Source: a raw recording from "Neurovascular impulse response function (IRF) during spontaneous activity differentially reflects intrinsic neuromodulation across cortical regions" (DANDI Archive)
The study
The authors image the dorsal cortex of awake, head-fixed mice wide-field during spontaneous activity, recording neuronal calcium, a neuromodulator sensor (norepinephrine or acetylcholine), and hemoglobin, with pupil, whisking and body movement. They ask whether neurovascular coupling depends on neuromodulation and arousal, and differs across cortical regions.

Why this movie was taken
It is one of many resting-state recordings; the excerpt was not chosen for what it shows and may be uneventful. Female Thy1-jRGECO1a mouse with GRAB-ACh; no stimulus. One hemisphere, front up, midline at left (possibly rotated or mirrored). Four simultaneous panels of one field, brighter meaning more, left to right: calcium (jRGECO1a, -3.7 to +12.7% dF/F); acetylcholine (GRAB-ACh, -2.9 to +6.7% dF/F); total hemoglobin (blood volume, -2.9 to +4.2 uM); deoxyhemoglobin (-6.4 to +6.7 uM). Processed change-from-baseline movies, smoothed, two 10 Hz frames averaged (about 0.2 s per frame), 0 to 37.2 s. Black is outside the brain mask. Single cells are not resolved; vessel outlines or dimming in panels 1-2 can be artefacts. No spatial scale. Pupil (run median 0.25): 0.25-0.31 until about 19.5 s, 0.30-0.35 until about 31.5 s, then 0.27-0.29. Whisking 0.03-0.10 throughout (run maximum 1.00).

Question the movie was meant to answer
How do calcium, acetylcholine and hemoglobin signals vary over space and time during spontaneous activity, and how do they relate to each other and to pupil size?

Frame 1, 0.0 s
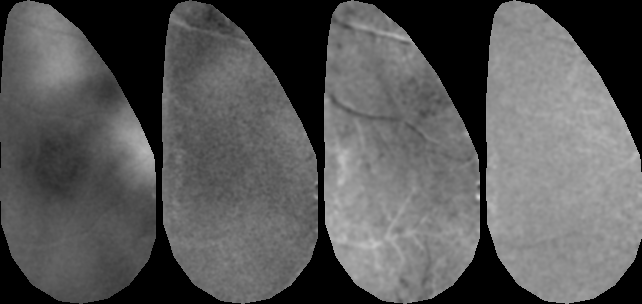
The system is the awake dorsal cortex and its blood supply. Thy1-jRGECO1a reports calcium mainly in pyramidal neurons and their processes, while GRAB-ACh reports extracellular acetylcholine, released largely by axons from the basal forebrain. Active neurons, with astrocytes and interneurons, normally signal arterioles to dilate. Blood volume then rises over about a second or two, and the extra flow usually washes out deoxyhemoglobin. Acetylcholine tracks arousal and can act on both neurons and vessels, so the experiment asks whether this coupling shifts with brain state and region.

The mouse is resting quietly, with its pupil slightly above the run median and little whisking. Its cortex is nonetheless locally active: pyramidal populations in a frontal, probably motor, territory and a lateral, probably somatosensory, one have raised calcium, while a medial area behind the frontal patch is near or slightly below baseline. Acetylcholine is low and fairly even, so cholinergic tone does not share this patchiness. Blood volume is modestly higher in posterior and medial cortex, including branching surface vessels, and does not match the calcium patches; it may reflect earlier activity. Deoxyhemoglobin is nearly uniform, slightly above baseline. One frame cannot reveal delays, so coupling remains untested.

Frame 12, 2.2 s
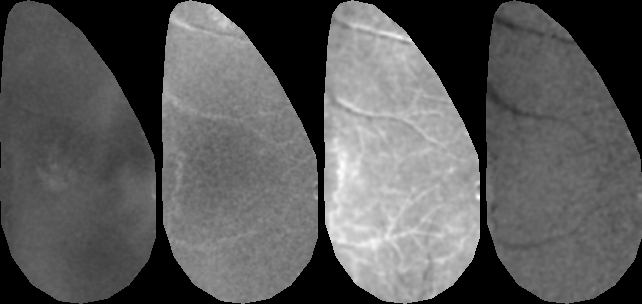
The cortex switches from frontal and lateral firing to a brief, widespread burst centred on its medial population. The starting frontal and lateral activity drops within 0.2 s, flickers, and returns at 1.0 s while the medial area is still in a trough. The medial area then fires strongly at 1.2-1.4 s, joined by a band reaching anterolaterally and a posterior patch. By 1.8 s calcium is near baseline almost everywhere, so this looks like brief synchronous firing followed by a shared lull, as is common in quiet wakefulness.

Acetylcholine rises in the same step as the medial burst, first frontally and then broadly, and partly subsides. With the pupil steady and whisking low, this is probably a small cholinergic transient.

Blood volume was already climbing from about 0.6 s. It dips briefly as the burst begins, then climbs to a peak at 2.0 s. Deoxyhemoglobin falls from 1.2 s, most visibly along large vessels by 2.2 s, consistent with inflow exceeding oxygen use. A peak 0.6-0.8 s after the burst suits neurovascular coupling, but the early start cannot be the burst's doing, and the rise is far broader than the medial patch. The earlier firing, a shared vascular drive or cholinergic dilation could each contribute, and one event cannot separate them.

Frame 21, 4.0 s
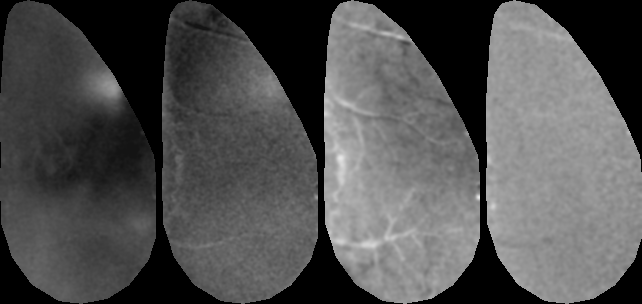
The cortex fires once more, then comes down while its blood response peaks again and unwinds. The earlier lull was not the end of the activity: the medial patch and its anterolateral band fire again, about half as strongly, at 2.4 s. From 3.2 s a broad medial-to-lateral territory drops below baseline, probably a synchronous low-firing phase. From 3.8 s a small anterolateral population is strongly active beside this quiet area, so neighbouring networks are no longer in step.

Blood volume sags at 2.4 s, as the second firing begins, and is back at its earlier peak by 2.8 s. It then declines, first anterolaterally, while medial and posterior vessels stay filled. The sag and rebound repeat what the first burst did, so each burst may bring a brief loss of blood before the rise. Deoxyhemoglobin is lowest near 2.4 s, then climbs slightly above baseline everywhere, as expected when extra inflow ends.

Acetylcholine peaks again frontally with the 2.4 s firing, then falls, most deeply in frontal cortex. Its faint anterolateral rise overlaps the new calcium spot, suggesting local release, although optical crosstalk is possible.

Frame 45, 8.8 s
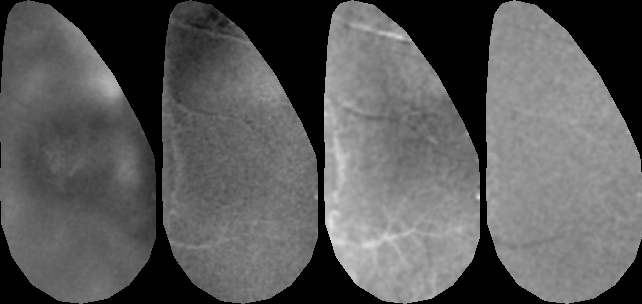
The cortex goes through a second activity-and-blood cycle, this time with a regional match. The anterolateral population fires repeatedly until 4.8 s, weakens, then fires strongly again at 6.2-6.4 s while the medial population is suppressed. At 6.8 s firing switches to the medial patch and posterior cortex for a few tenths of a second, then the medial patch sinks again until about 7.8 s.

Blood volume rises anterolaterally from about 4.8 s, roughly a second after firing began there, and climbs highest there at 7.0 s. The wider rise peaks at 7.2-7.4 s, favouring the midline and posterior vessels and weakest over the quiet centre. This fits local neurovascular coupling on top of a shared vascular rise. Deoxyhemoglobin first climbs to a peak near 5.2 s, most clearly in probable draining veins, then reaches its minimum near 7.8 s, after the volume peak, as fresher blood washes through. By 8.8 s both have largely relaxed, and the medial patch is recovering.

Acetylcholine bottoms out frontally at 5.6 s, jumps at 6.8 s with the medial firing, then falls. The jump is largest in frontal cortex, where calcium barely rises, which argues against calcium crosstalk alone, though vessel traces opposing deoxyhemoglobin suggest imperfect hemoglobin correction. The pupil shows no matching arousal.

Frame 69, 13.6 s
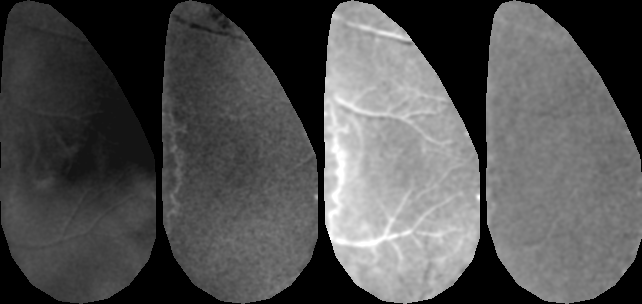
The cortex runs through two medial bursts, each with its own blood response, and ends in a deep, widespread lull. The anterolateral firing at 8.8 s is followed by a local blood-volume rise there by 9.2-9.6 s, repeating the regional match. At 10.0-10.2 s the medial patch fires strongly with its anterolateral band and a posterior patch. Blood volume dips at that moment, then rises broadly to a peak at 10.8 s, and deoxyhemoglobin is lowest at 11.2-11.4 s, clearest along probable draining veins.

The lateral population fires at 12.0 s beside a suppressed medial area, and firing passes to frontal and medial cortex at 12.6 s, when blood volume is at its low. From 13.2 s calcium collapses across frontal, medial and especially lateral cortex, sparing posterior areas, while volume surges everywhere by 13.4-13.6 s. That surge comes about a second after the 12.6 s burst and could answer it. Absorption by the added blood may deepen the calcium dip, since vessels show through.

Frontal acetylcholine pulses at 10.2 and 12.8 s, each with a medial burst and each 0.6-1.0 s before a volume peak. Cholinergic and neuronal effects on the vessels therefore cannot be told apart here. Pupil and whisking remain in their quiet ranges.

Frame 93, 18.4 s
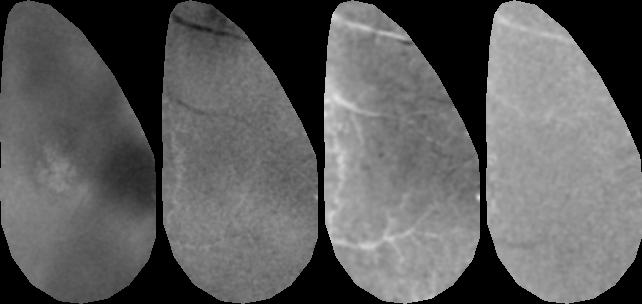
The cortex comes out of its lull with firing passing repeatedly between lateral and medial networks. A small medial focus grows into a patch-wide burst at 14.6 s beside a quiet lateral territory. Lateral and posterior populations fire at 16.0 s, and the medial patch follows at 16.2-16.4 s. Anterolateral and lateral cortex then fire strongly at 17.8 s while the medial patch is silent, and the medial patch is active again at 18.4 s. This suggests activity handed from one territory to the next by shifting synaptic drive, perhaps with mutual inhibition, rather than one global state.

The blood surge unwinds within a second. Deoxyhemoglobin falls in large draining veins until about 14.4 s, then rebounds. A smaller, broad volume rise peaks at 17.0 s, 0.6-0.8 s after the medial burst, and lasts longest posteriorly, fitting the strong posterior firing at 16.4 s. Volume then drops laterally and deoxyhemoglobin rises again.

Frontal acetylcholine rises with each medial burst, at 14.6 and 16.4 s, and sinks between them, lowest near 14.2, 15.8-16.0 and 17.8-18.2 s. Its troughs include the strong lateral firing of 16.0 and 17.8 s, so it follows the medial population and not activity in general. Pupil size and whisking stay in their quiet ranges.

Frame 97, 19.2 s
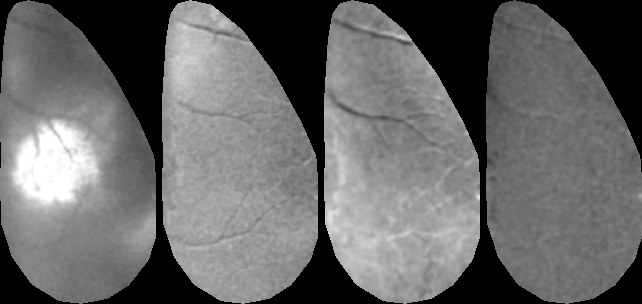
The medial pyramidal population gathers into the strongest synchronous burst so far. Its modest activity at 18.4 s was not the run-up: it sinks with a wider frontal-lateral territory to a trough at 18.8 s, recovers slightly at 19.0 s, then jumps to the top of the calcium range by 19.2 s. Such a steep rise from a lull suggests recurrent excitation or a shared thalamic or sensory volley. The fairly sharp border suggests one functional area, perhaps trunk or hindlimb somatosensory cortex, so a small body movement could contribute.

Acetylcholine jumps with the burst, but is highest frontally, so calcium crosstalk alone does not explain it. It comes just before the wider-pupil period, consistent with mild arousal.

Deoxyhemoglobin begins falling by 19.0 s, before the main burst, and drops everywhere by 19.2 s, when blood volume reverses in frontal vessels. This is too early to be the burst's vascular response. Such an abrupt global drop could also inflate the acetylcholine rise through imperfect hemoglobin correction.

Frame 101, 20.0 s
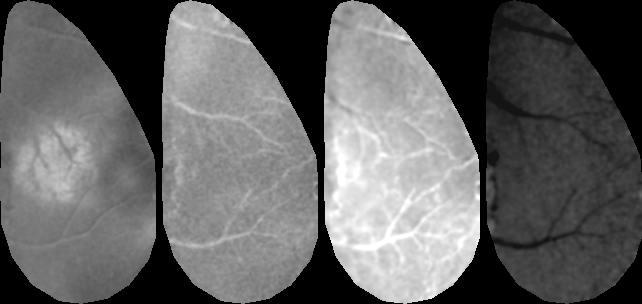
The burst winds down while the cortex mounts a large blood response. The medial patch's calcium falls by almost half over 0.8 s but stays raised with nearly the same border, so the burst did not spread; the slow tail could be continued firing, indicator decay or both. A smaller posterolateral population stays active alongside it, weakening slightly by 20.0 s.

Blood volume climbs together in the burst territory, the cortex lateral to it and posterior cortex by 19.6 s. By 20.0 s it has risen by about 2 uM in the patch and by 1.6-1.7 uM posteriorly and along the midline, but only about 1 uM frontally and laterally. The largest gain over the firing patch fits neurovascular coupling at under a second, while the comparable gain in less active posterior cortex points to a shared vascular drive too. Deoxyhemoglobin falls everywhere, deepest in probable draining veins, meaning supply outpaces oxygen use well beyond the patch.

Frontal acetylcholine eases a little after 19.6 s but stays raised as the pupil enters its wider period, consistent with a cholinergic rise linked to mild arousal. Its vessel traces flip as deoxyhemoglobin drops, again indicating imperfect hemoglobin correction.

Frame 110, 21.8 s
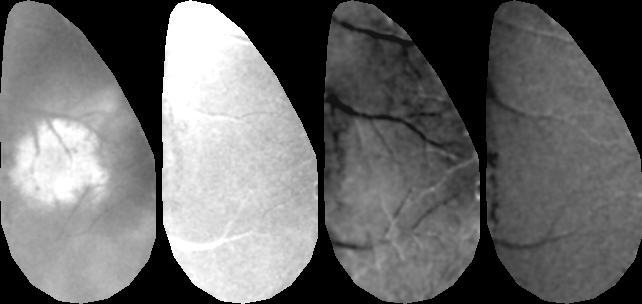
The medial pyramidal population now fires in repeated bursts rather than one. It rebounds at 20.4 s, drops to near baseline between 20.8 and 21.2 s, then fires again, peaking at 21.8 s with an anterolateral band joining in. That collapse within 0.4 s means the earlier slow tail was mostly continued firing, not indicator decay. Probably recurrent excitation alternates with inhibition or adaptation.

Acetylcholine climbs from 20.4 s, most at the frontal margin, dips as the patch falls quiet, then surges across the hemisphere at 21.8 s, highest frontally. Blood volume and deoxyhemoglobin rise only modestly at that step, which would dim the sensor rather than brighten it, and the surge extends far beyond the patch. A basal forebrain arousal signal is therefore likely, matching the wider pupil.

Blood volume falls despite renewed firing, deepest frontally and along large vessels at 21.6 s, just as the patch reignites; the active territory keeps more than frontal cortex, suggesting local dilation against a global fall. Arousal-linked noradrenergic constriction is possible but unmeasured here. Deoxyhemoglobin bottoms near 20.2 s, then recovers as the flush of inflow ends.

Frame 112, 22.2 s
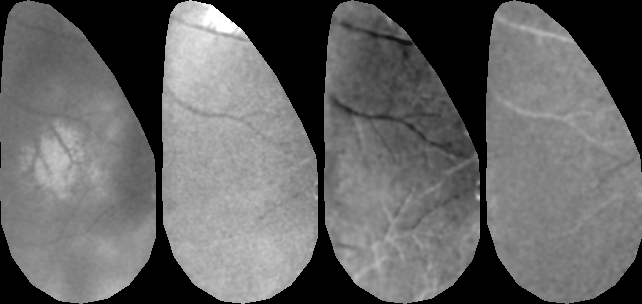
The medial population's renewed burst ends abruptly. Its calcium stays high at 22.0 s, strongest at the posterolateral edge, then shrinks by 22.2 s to a weaker central core as the anterolateral band fades. Calcium also drops around the patch and at the posterior margin, which had briefly brightened. Inhibition or adaptation probably stops the local firing while shared drive weakens, although indicator decay leaves the residual signal ambiguous.

Acetylcholine starts falling broadly at 22.0 s, before the patch collapses, so the two signals separate again. It remains above baseline and highest at the frontal margin, fitting a fading cholinergic pulse during the wider-pupil period. Deoxyhemoglobin returns to about baseline in the same steps while vessel traces flip in the acetylcholine signal, so imperfect correction may exaggerate the fall and part of the earlier surge.

Blood volume recovers by 22.2 s medially and in posterior branching vessels, but frontal vessels stay depleted. The medial recovery could be a delayed response to the burst, but the posterior refilling suggests a broader vascular component.

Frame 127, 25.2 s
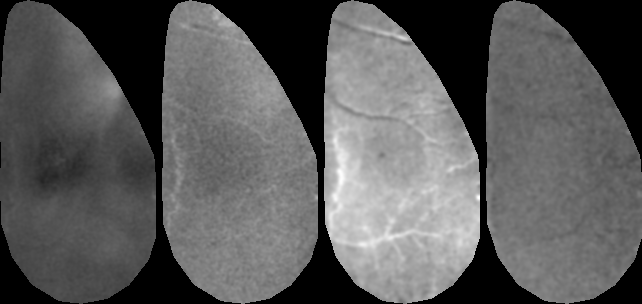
The medial population falls silent, bursts once more, and the cortex then launches a broad blood-volume surge. The last active core fades by 23.2 s and drops below baseline at 23.4-24.0 s. The patch then fires again at 24.2-24.6 s, peaking at 24.4 s at under half the strength of the big bursts, and by 24.8 s it is silent again alongside a lateral area. This suggests brief excitation cut off by inhibition, adaptation or withdrawn drive. By 25.0-25.2 s an anterolateral population is active again.

Blood volume starts to rise at 24.6 s, first and most along the midline, and is up everywhere by 25.2 s, least in frontal cortex. The lateral part of the patch fills less than the cortex beside the midline, although the patch had fired 0.8 s earlier, so this surge does not simply map the burst; a shared vascular drive is needed. Deoxyhemoglobin climbs to a peak at 24.4 s, then drops below baseline by 25.0-25.2 s, consistent with a flush of inflow.

Acetylcholine subsides until 24.0 s, then jumps at 24.4 s with the medial burst, highest frontally, just before the surge. Cholinergic dilation is possible, but the burst itself is an equally good candidate. The bright midline strip over the filled vessels is probably hemoglobin contamination.

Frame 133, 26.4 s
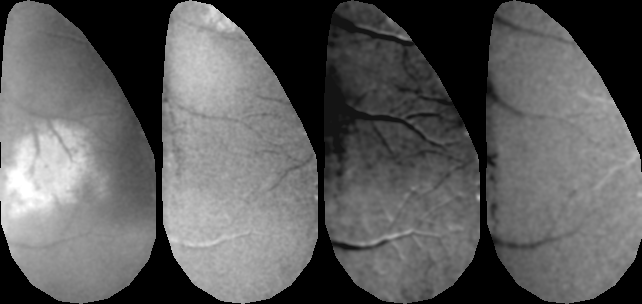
The medial pyramidal population ignites into another strong burst, and this time a small starting site is visible. Lateral cortex is active at 25.6-26.2 s while the medial area stays suppressed until 26.0 s. A compact medial core then fires at 26.2 s, and by 26.4 s the activity fills most of the patch and spreads past its usual border to the midline and backward. It is wider than earlier bursts, though not more intense. Recurrent recruitment fits this; so would sensory input reaching the core first.

Acetylcholine, low frontally until 26.2 s, rises with the burst across the hemisphere, highest frontally, consistent with a cholinergic arousal pulse during the wider-pupil period.

Deoxyhemoglobin is lowest around 25.6 s, then rises as the surge unwinds. Blood volume falls gradually, first anterolaterally, then plunges frontally and along the midline within 0.2 s. That is too fast for a response to this burst. Rapid venous emptying is possible, but paired bright and dark vessel edges suggest brain displacement, perhaps from a small body movement that also drove the firing and acetylcholine.

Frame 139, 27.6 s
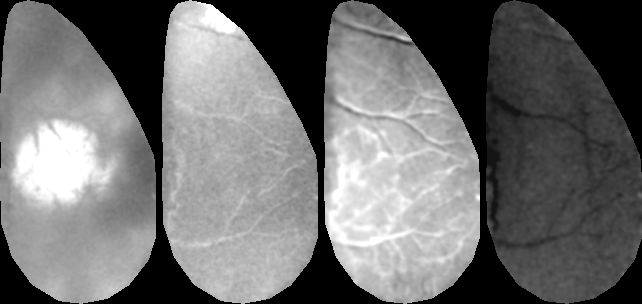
The medial pyramidal population now sustains its firing, and a large blood response follows. Activity withdraws from the midline by 26.8 s and concentrates in the patch, eases at 27.2 s, then intensifies again by 27.6 s with a small lateral satellite and an anterolateral band. The border returns to that of earlier bursts, which suggests recurrent excitation held within one functional area by surrounding inhibition, or continuing input to it.

Blood volume refills from 26.8-27.0 s, fastest along the midline and in the burst territory, which gains more than 3 uM by 27.2 s, and least posteriorly, where less had been lost. By 27.6 s the medial vascular network is strongly filled, just over a second after burst onset, while frontal and lateral cortex hold less than half as much. That regional match fits neurovascular coupling, although part of the early refilling is probably recovery from the plunge. Such graded refilling suggests that the plunge was partly vascular, not displacement alone.

Deoxyhemoglobin rises until 26.8 s, then falls, steeply at 27.4 s, with veins clearing by 27.6 s, consistent with inflow outpacing oxygen use.

Acetylcholine peaks broadly at 26.6 s, dips with the firing at 27.2 s and rises again with it by 27.6 s, staying highest at the frontal margin. The cholinergic signal thus follows the firing's ups and downs, although it declines overall while firing strengthens.

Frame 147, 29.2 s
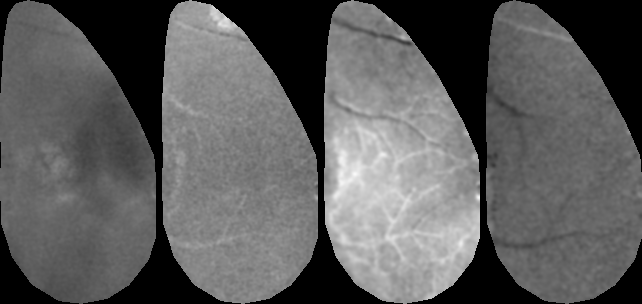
The medial pyramidal population shuts off, reignites once more, then falls nearly silent. Its burst holds through 27.8 s, shrinks to a weak core by 28.2 s, and refills almost the same patch by 28.4-28.6 s with little of the anterolateral band. By 29.2 s only faint remnants persist beside a weakly active lateral area. Repeated ignition within one border fits recurrent excitation cut off by inhibition or adaptation, or pulsed input to one functional area.

Acetylcholine dips at 28.2 s, then surges hemisphere-wide by 28.6 s, highest frontally, and subsides by 29.0 s. It keeps rising between 28.4 and 28.6 s while blood volume hardly changes, so hemoglobin error alone is an unlikely cause.

Blood volume peaks at 28.0 s, strongest over the medial territory that has been firing for over a second. It then drops sharply over 0.4 s, mostly frontally and along large vessels, the fall starting at 28.2 s, just before the patch reignites, and refills medially and posteriorly by 29.0 s. Seeing this pairing again suggests a shared arousal or small movement event, though low whisking argues against vigorous movement. Deoxyhemoglobin, lowest around 27.8 s, has recovered only about halfway by 29.2 s, so the flush is still under way.

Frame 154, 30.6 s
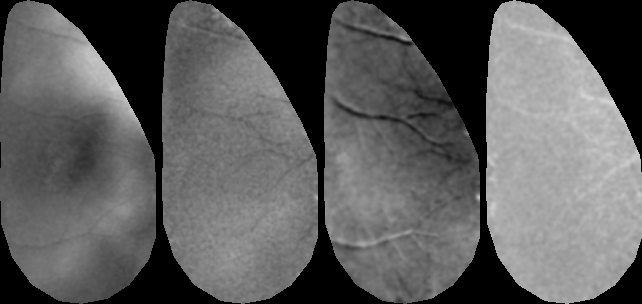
The cortex switches from medial to anterolateral firing while the blood response to the earlier bursts drains away. The last medial remnants fade by about 30.0 s, and the medial and central territory sinks into a deep trough by 30.4 s. Anterolateral pyramidal neurons show the first sign of firing at 30.2 s and are strongly active by 30.6 s, with weaker posterolateral activity, resuming the alternation seen earlier. Lateral inhibition or shifting thalamic drive could explain it.

Blood volume falls progressively over about a second, deepest anterolaterally, while medial and posterior cortex keep more. Its low over newly active cortex is not a paradox: blood lags firing by about a second, and this territory had shared little in the medial bursts. Deoxyhemoglobin climbs above baseline everywhere, and the posterior vein loses its well-oxygenated blood last, as expected when the flush ends.

Acetylcholine falls in medial frontal cortex although the pupil remains in its wider period, so pupil size does not track each brief cholinergic change. Its vessel traces flip as deoxyhemoglobin rises, again suggesting imperfect correction.

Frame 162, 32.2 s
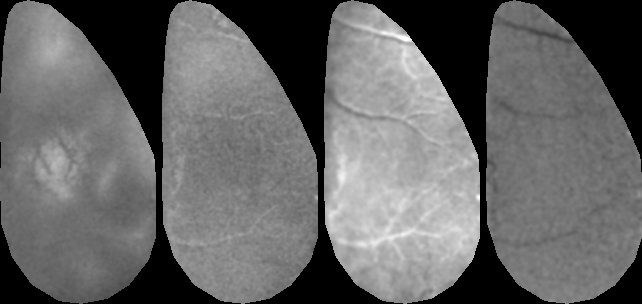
The cortex falls into a lull, refills with blood, and then reignites its medial pyramidal population. Anterolateral firing fades after 30.8 s, a weak medial burst at 30.8-31.0 s dies by 31.4 s, and medial cortex stays low until 32.0 s while lateral neurons become active. By 32.2 s the familiar patch fires moderately, about a third as strongly as the big bursts, with a frontal focus, although the pupil has narrowed, so this bursting does not need the wider-pupil state.

Blood volume, lowest at 30.8 s, is high everywhere by 31.8 s. It gains most anterolaterally, about a second after that territory's firing, and less over the medial patch, a clear regional match added to a shared rise that precedes the 32.2 s burst. Deoxyhemoglobin climbs steadily to the highest level so far at 31.2 s, soon after the blood-volume low, then clears below baseline by 32.2 s, last in large, probably draining veins. Reduced flow followed by inflow fits.

Acetylcholine pulses frontally with the weak medial burst at 31.0 s, bottoms at 31.8 s and rebounds with the 32.2 s burst, mainly frontally. It stays lower over central cortex, including the firing patch, which argues against simple calcium crosstalk.

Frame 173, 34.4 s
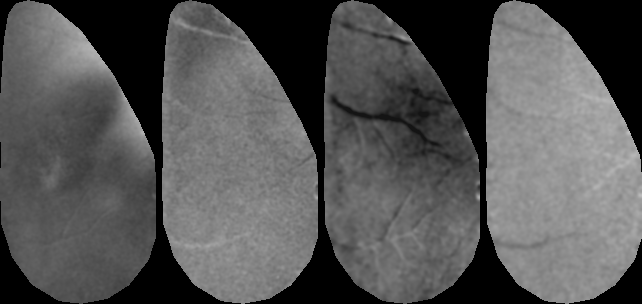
The medial burst gives way to another lull, then firing shifts to the anterolateral margin as the blood response drains. Medial calcium weakens by 32.6 s while a posterolateral band briefly joins in, and the patch is below baseline by 33.4 s. A weak core returns from 33.6 s beside a deeply suppressed strip. By 34.4 s pyramidal neurons just outside that strip, along the anterolateral edge, fire strongly. So sharp a border suggests local inhibition or differing thalamic drive.

Blood volume stays high until 32.8 s, perhaps prolonged by the burst, eases from 33.0 s and falls faster from 33.4-33.6 s, deepest over the suppressed strip and frontal vessels. Less blood would brighten fluorescence, so the calcium dip is not absorption. The decline begins before the strip goes silent at 33.4 s, so that suppression cannot have started it, and a shared or constricting influence is as plausible as delayed coupling. Deoxyhemoglobin is lowest at 33.0-33.6 s, especially in veins, then exceeds baseline as inflow wanes.

Frontal acetylcholine peaks near 32.6 s and then falls, even as frontolateral calcium rises, so local firing does not simply set cholinergic tone.

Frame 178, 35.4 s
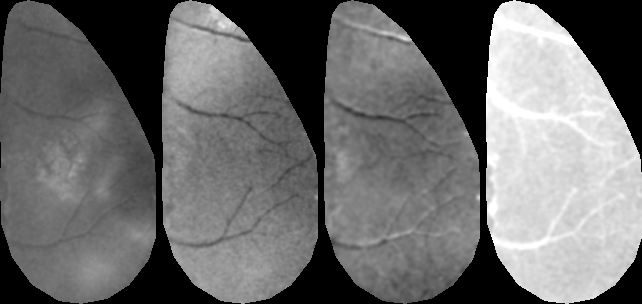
The cortex becomes strongly deoxygenated again, slightly less than at 31.2 s, while firing moves from the anterolateral margin through frontal cortex and back to the medial population. The lateral focus is strongest at 34.6 s, and medial frontal neurons peak at 34.8 s as the medial patch sinks into a trough. That patch reignites by 35.4 s with small lateral and posterior satellites, suggesting shifting drive among connected areas.

Deoxyhemoglobin climbs everywhere to a peak at 35.4 s, highest in probable draining veins. Reduced inflow with continuing oxygen use explains a rise this global better than local firing does. Blood volume, lowest anterolaterally until 34.6 s, stays below baseline until 35.2 s and begins a general recovery by 35.4 s. That recovery starts within 0.2 s of the medial reignition, too early to be its response, and could follow the lateral and frontal firing of 34.6-34.8 s or a shared drive.

Acetylcholine rises frontally at 35.2-35.4 s, together with the medial reignition, after frontal calcium has faded and with the pupil narrower. Its vessel traces darken as deoxyhemoglobin rises, so the same correction error would probably hide this rise rather than create it, which favours real cholinergic release.

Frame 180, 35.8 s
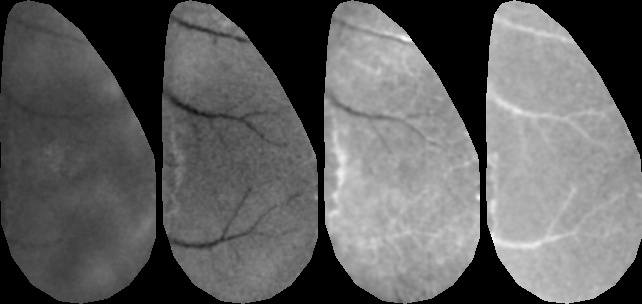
The medial burst shuts off within 0.2 s and a new wave of blood begins filling the oxygen-poor cortex. At 35.6 s the medial patch and its lateral satellite collapse while a posterior population keeps firing. By 35.8 s that population also weakens, and only a faint medial core and a modest anterolateral focus are active. So brief an ignition again fits inhibition or adaptation ending the local firing.

Blood volume rises along the midline and in frontal cortex by 35.6 s and everywhere by 35.8 s, least anterolaterally and at the posterior pole. This is early and broad for a response to the medial burst alone; the lateral and frontal firing about a second earlier, or a shared vascular drive, probably contributes. Deoxyhemoglobin stays high at 35.6 s, then drops everywhere but remains above baseline, highest in probable draining veins, as expected if fresh inflow reaches them last.

Acetylcholine falls broadly at 35.6 s, before most of the deoxyhemoglobin fall, staying highest frontally, so a brief cholinergic pulse is probably fading. Absorption by the added blood may exaggerate this fall and the calcium drop.

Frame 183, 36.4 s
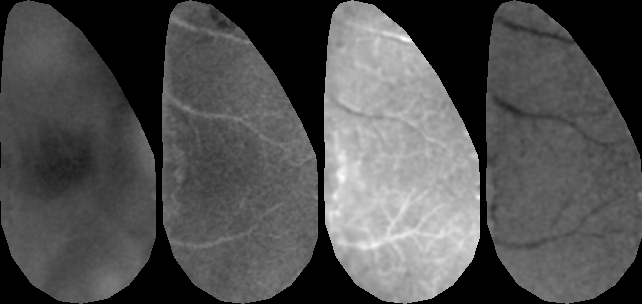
The medial pyramidal population goes from a failing burst into deep local silence while the wave of fresh blood sweeps through the cortex. Its last core is gone by 36.0 s, and by 36.2-36.4 s a compact trough occupies the burst territory while surrounding calcium stays higher. Absorption by such widespread added blood cannot make so local a dip, so inhibition, adaptation or lost thalamic drive is likelier. The anterolateral focus also fades, leaving a weaker dip there by 36.4 s.

Blood volume climbs to a peak at 36.2 s, strongest along the midline and posterior branching vessels. It stays high over the silenced patch, as a lagged response to earlier firing or a shared vascular drive would predict.

Deoxyhemoglobin reaches baseline in tissue at 36.0 s while probable veins are still about 1 uM above it, and both are below baseline at 36.2 s. The veins therefore trail by a fraction of a second as fresh blood washes through, and their larger swing also reflects the hemoglobin they hold.

Acetylcholine is back near baseline, lowest over the silent patch and medial frontal cortex, through less local release or, over the patch, crosstalk. Its flipped vessel traces again suggest imperfect correction.

